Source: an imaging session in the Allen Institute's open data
# An echo of the last picture in the visual cortex of a running mouse

A picture flashes for a quarter of a second and the screen goes grey. Some 400 ms after it has gone, a small group of excitatory neurons reaches its peak, and which of them fire depends on which picture it was. In this mouse such cells were commonest in the anteromedial visual area, AM. The animal's job was to compare each picture with the one before, so they look like the memory the task requires.

The mouse supplied a test of that idea. It worked well for half an hour and then gave up, while the pictures kept coming. The late activity collapsed, as a working memory should. But when the idle mouse broke into a run, the activity came back, on average at full strength, with no return to the task. The echo seems to come with running, whether or not the animal has a use for it.

## The circuit and the experiment

Primary visual cortex (V1) passes signals to a ring of higher areas. The lateromedial (LM) and anterolateral (AL) areas lie on its outer side, and AM lies on its inner side, bordering parietal cortex. All four were imaged together in a four-month-old male mouse whose excitatory neurons made the calcium indicator GCaMP6f. Each area was sampled about 11 times a second at two depths, near 170 and 270 µm. These correspond roughly to upper layer 2/3 and to its lower part or the top of layer 4. There were 959 cells, leaving out 38 likely duplicates or shadows of other cells. "Activity" here means firing inferred from calcium transients.

One of eight natural pictures appeared for 250 ms every 750 ms. It repeated several times and then changed, and a lick after the change earned water. Occasionally a flash was omitted. This was the mouse's third session with this set of pictures, after training on another. Five minutes of steady grey preceded and followed the hour-long task.

For 32 minutes the mouse ran at about 30 cm/s, stopping to drink, and reported 121 of 144 changes. It reported none of the remaining 162, probably because it had drunk enough. In that second period it mostly sat still, but it made 28 bouts of running. All measurements below come from this one session. Other work is attributed, and mechanisms are conjecture.

## Three groups of cells carry the picture across the gap

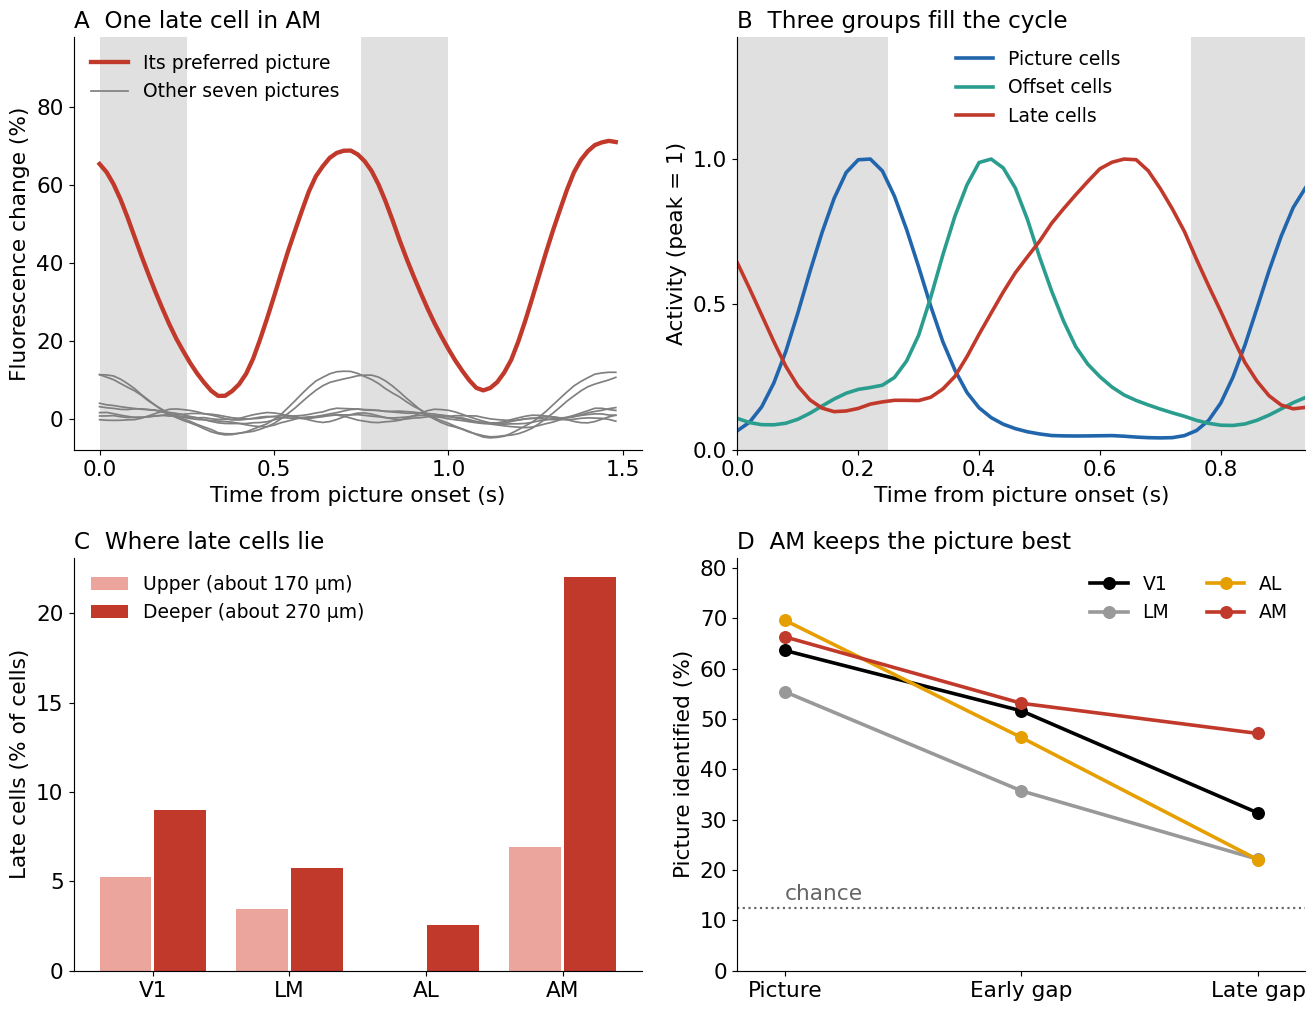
Grey bands in the figures mark when pictures are due on the screen. Of the 959 cells, 630 (66%) distinguished among the pictures, and they can be sorted by when they fired most. The largest group, 379 picture cells, peaked about 220 ms after picture onset. Another 185 offset cells peaked at 420 ms, shortly after the picture vanished. The last 66, the late cells, peaked at 640 ms, just before the next flash. The groups are divisions of a continuum, but the point is plain: 40% of selective cells did their best signalling while the screen was blank.

The late cells were choosy, though less so than the others. On trials not used to identify them, they were about five times as active after their preferred picture as after the rest, against about ten times for picture cells. Firing was sparse throughout. A typical cell in any group gave a detectable transient on only 5 to 8% of its preferred flashes during running.

Late cells made up 16% of cells in AM, 7% in V1, 5% in LM and 1% in AL. In the deeper AM plane they reached 22%. While the mouse worked and ran, 150 cells from any one area identified a picture on the screen 55 to 70% of the time, where chance is 12.5%. In the last 200 ms of the gap, AM still identified it 47% of the time. V1 had fallen to 31%, and LM and AL to 22%. Speed, pupil, gaze, licking and brain movement together gave only 14%.

A slowly fading indicator cannot explain the clearest cases. In 29 late cells, 16 of them in AM, raw fluorescence was reliably still climbing late in the gap. It rose by a median of 4.9%, while the surrounding mesh of axons and dendrites changed by 0.1%. The other late cells are less certain.

Hu and colleagues (2021, PLoS Computational Biology) concluded that adaptation explains memory in this task better than persistent firing does. They recorded in V1 and AL, and AL is where late firing was rarest here. Stronger recurrent excitation or slower inhibition could give AM its advantage, though one field of view per area cannot separate an area's character from the part of the picture it happened to see.

## The echo follows running, even after the mouse quits

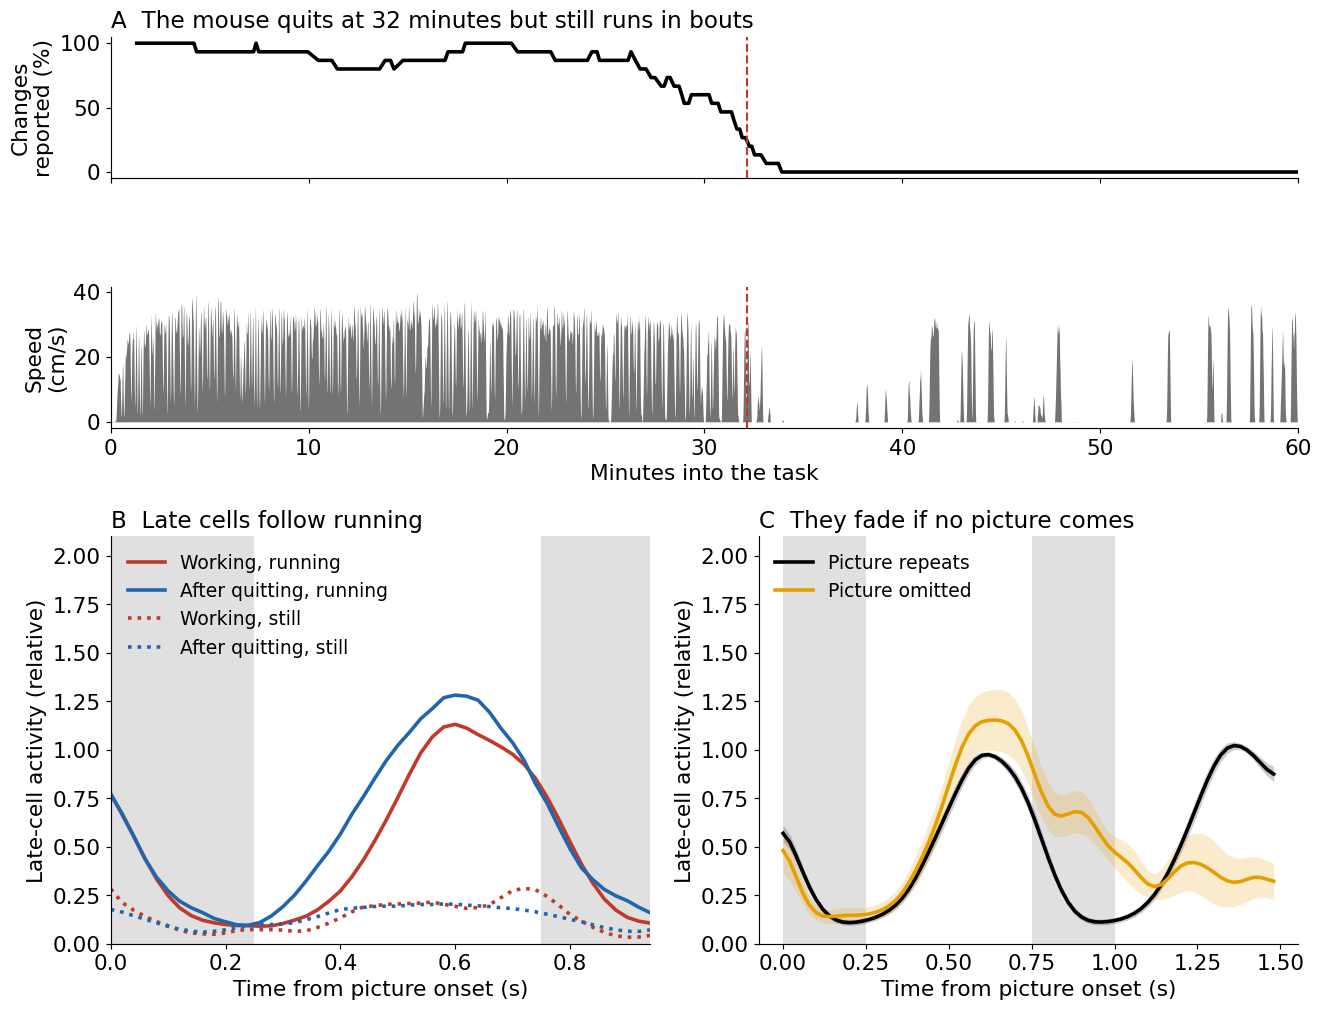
Take the late cells identified during work, and call their activity during working runs 100%. After the mouse quit and sat still, they fell to 18%. During runs after quitting they were back at 104% (95% interval, 79 to 137%). They also fell to 18% during the pauses within the working period, when the mouse was usually drinking. The information in AM followed the same course. Late in the gap it identified the picture 45% of the time in idle runs, almost as well as during work, but only 24% of the time at rest.

Picture cells identified during work also fell at rest, to about 30%. Choosing cells during work exaggerates both losses, especially for picture cells, because others took over when the mouse sat still. With cells chosen from the whole hour, late cells kept 34% and picture cells 70%. A resting cortex still registered the picture, in partly different cells, but lost most of its aftermath.

Fading of the preparation cannot account for a signal that returns with running. The eye is a more serious rival. After quitting it sat about 15% of a pupil's width to one side at rest, and swung back during runs. But it stayed put in the drinking pauses, when late cells fell just as far. At matched eye position or pupil size, they were still about four times as active in running as at rest. Picture cells gained nearly threefold at matched eye position, so the late cells' special sensitivity to running is less secure than the dependence itself.

Running is known to raise visual responses and to recruit several kinds of inhibitory neuron (Pakan and colleagues, 2016, eLife). It also shifts V1 neurons from transient to sustained responses (Horrocks and colleagues, 2024, Nature Communications). A likely reading is that running brings late cells close enough to threshold for a weak after-effect of the picture to make them fire.

## The echo fades within a second and does not predict success

Firing that rises before each flash might anticipate the coming picture. The late cells gave little sign of that. They already fired after the first flash of a new picture, and they did not grow with familiarity within a series: after a dozen or more repeats their activity was 94% of that after four to eleven.

Omitted flashes showed the echo's natural lifetime. When the preferred picture returned on schedule, the cells' picture-specific activity dropped to 10% of its late-gap level. When the flash was omitted, 45% remained over the same interval. It then dwindled to about 13% by a little over a second after the picture had gone, with no second peak ahead of the next flash. AM's accuracy slid from 45% to 27%, 20% and 18% in successive quarter seconds. So the very picture that sets a late cell going also shuts it off.

One guess is a rebound. The picture would excite the cell and inhibit it at once, and the excitation would outlast the inhibition. That excitation need not arise in cortex, since an afterimage on the retina could supply it. A mere return to background firing is not enough, because 59 of the 66 late cells were more than twice as active after their picture as during runs in front of a steady grey screen.

Nothing showed that the mouse used the echo. Four pictures claimed 52 of the late cells and the other four only 14. Yet the mouse detected 81% of changes away from the well-represented pictures and 87% away from the others. Late-cell activity was marginally weaker before misses, but the difference vanished among trials in which the mouse was running. With only 23 misses during work, a modest contribution could have escaped notice.

## A change signal precedes correct licks, but hardly precedes false ones

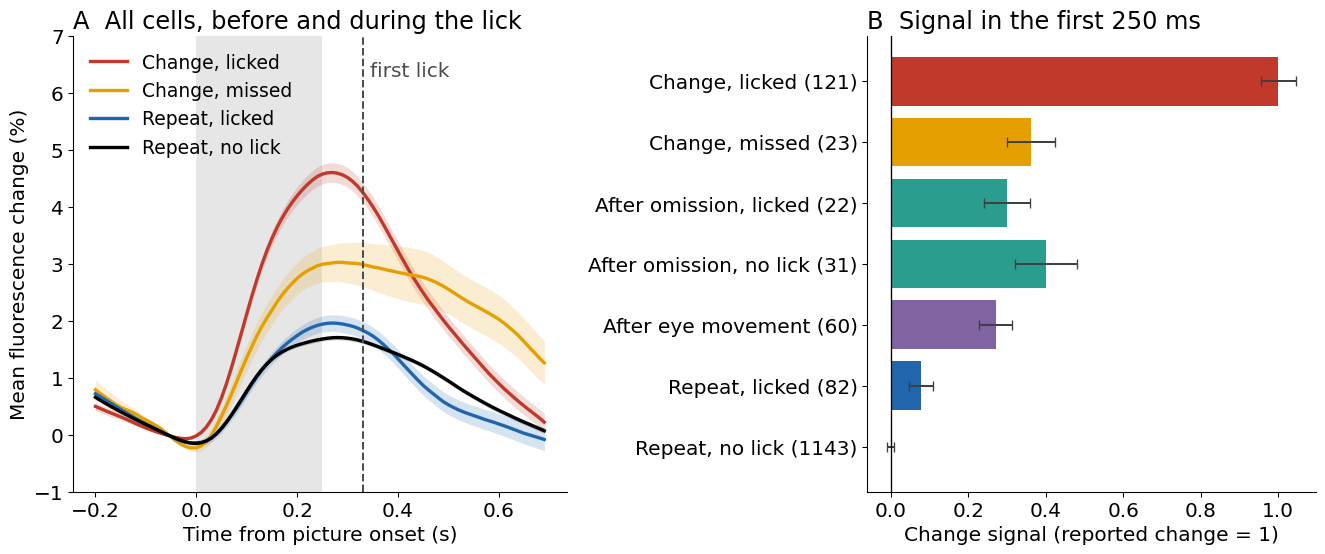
The mouse was fast and regular. Its median lick came 331 ms after a change, and half of all correct licks fell between 314 and 348 ms. It was already braking by about 180 ms. The cortex was ahead of both. By 125 ms the population ranked a reported change above an ordinary repeat in 80% of comparisons, and by 200 ms in 95%.

In the first 250 ms, reported changes evoked 2.6 times the activity of a repeat, and missed changes 1.5 times. Most misses came as the mouse was losing interest, but the difference survived allowance for time, speed and picture. The whole population was already about a third quieter just before a miss, even during running, so a lapse of alertness may weaken both response and report.

The boost on reported changes was larger in the deeper plane of V1 (4.0-fold against 2.0), AL (3.2 against 1.7) and AM (3.3 against 1.7), though in V1 and AL plain fluorescence showed a smaller difference. LM showed no reliable difference (2.5 against 3.2). A new picture probably finds fresh, unadapted synapses, as Hu and colleagues proposed.

False licks were different. On a scale where the population's pattern for an ordinary repeat is 0 and for a reported change is 1, the 82 repeats that drew a lick scored just 0.08. Missed changes scored 0.36. The imaged cells thus signalled change far more strongly when the mouse ignored a real one than when it licked at nothing. Activity in the preceding gap did not forecast false licks either. Those licks may arise from an urge generated elsewhere, with the flash only setting their timing.

The mouse almost never licked at an omission, but it licked at 22 of 53 flashes that followed one, compared with 7% of ordinary repeats. Those returning pictures evoked about a third of a change signal, as expected if synapses partly recover during the longer gap. Against a simple threshold account, the signal was no larger when the mouse licked (0.30) than when it held back (0.40).

## The change response outlasts the task, but wanes in LM

After quitting, the mouse happened to be running during 24 changes. In V1 these evoked 3.2 times the activity of a working-period repeat, no less than the 2.8 for reported changes. AM also showed no loss, and AL was intermediate. In LM they evoked 1.7 times, against 2.9 for reported changes.

That looks like the loss of a boost tied to the task, but LM was already fading while the mouse worked. Its response to reported changes fell from 3.2 in the first ten minutes to 2.2 in the last ten, and its response to repeats fell in step. That decline, if it continued, would account for all of the later loss. Slow habituation, waning motivation or drift of the preparation could each produce it. V1 declined more gently and recovered in the idle runs, when the pupil was a fifth wider than during work.

At rest, changes evoked about half the activity of reported ones. In plain fluorescence, however, rest and idle running gave similar responses, so running's part in the change response is uncertain.

## Preferences hold, but small eye movements swap many active cells

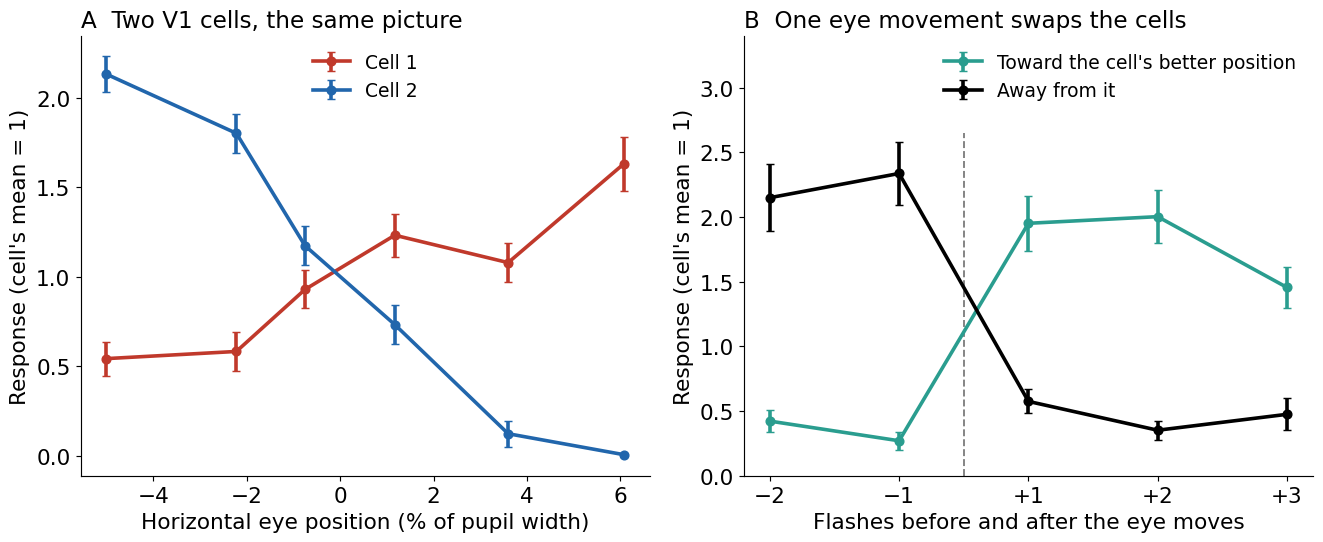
Cells kept their favourite picture fairly well. Two interleaved samples of the working period gave the same favourite in 75% of selective cells, which is about the ceiling for such sparse firing. The first and second halves of work agreed in 68%. Similar-sized samples from work and from after quitting agreed in 54%, far above the one in eight expected by chance and close to the 59% between two samples of the idle period.

The strength of a response was much less steady, and the eye was a major reason. Among 210 cells that responded often enough to judge, 132 (63%) depended on horizontal eye position during working runs, beyond any effect of time, speed, pupil or brain movement. They split evenly, 67 favouring one direction and 65 the other, and they occurred in all four areas and all three timing groups. Across the 210, the median response differed 3.9-fold between eye positions only about 9% of a pupil's width apart. Resting brightness differed by just 0.1%, so the cells were not simply moving out of focus.

The switch was immediate. On 43 occasions the eye jumped while one picture kept repeating. Sensitive cells for which the new position was better went from 0.3 to 2.0 times their mean response by the next flash. Those for which it was worse went from 2.3 to 0.6. The population shifted in the predicted direction after 40 of the 43 jumps.

Most likely the jump slides different edges into each cell's receptive field. The eye's larger shift at rest may likewise explain why other cells took over then, so some of the apparent drift in preference may have happened on the retina.

One might expect such a swap to look like a new picture, and weakly it did. Flashes after an eye movement scored 0.27 on the change scale, a little below missed changes. They drew a lick 13% of the time, not reliably above the usual 7%. The signal may be small partly because the swap is incomplete. The population's pattern for one picture correlated 0.40 across eye positions, against 0.87 at the same position and 0.08 between pictures.

## Three unusual cells

One upper AM cell looked like a reward neuron. It fired within two seconds of 89% of rewarded licks, and in only 3% of the two-second spans before them. But it also fired at 69% of the stops the mouse made without licking, against 11% of comparable spans at rest. It is better described as marking the end of a run.

One deeper AL cell looked like a detector of missing pictures, being about 19 times as active during an omitted flash as during a real one. Yet it was also about three times as active during runs in front of a steady grey screen as during runs in the task. It is probably a running-driven cell that every picture suppresses, and it needs no expectation to explain it.

One upper V1 cell was about 50 times as active in running as at rest, with nothing on the screen. During working runs it fired in 166 of 183 cycles of one picture, mainly in the gaps, and in none of 219 cycles of another. The second picture silenced it right through the blank interval. A recent picture can therefore leave its mark as a lasting veto on activity that running would otherwise produce.

## What this adds up to

In this mouse, the upper layers of visual cortex held two records of the recent past. One showed itself as a larger response to a new picture. It tracked the mouse's reports during work, but persisted after they stopped. The other was actual firing in the gap, strongest in deeper AM, lasting under a second and tied to running. Comparing only the working and idle halves of the session would have made that firing look like task memory. Whether any downstream circuit reads it is open, and silencing AM during the gap alone would be the direct test.

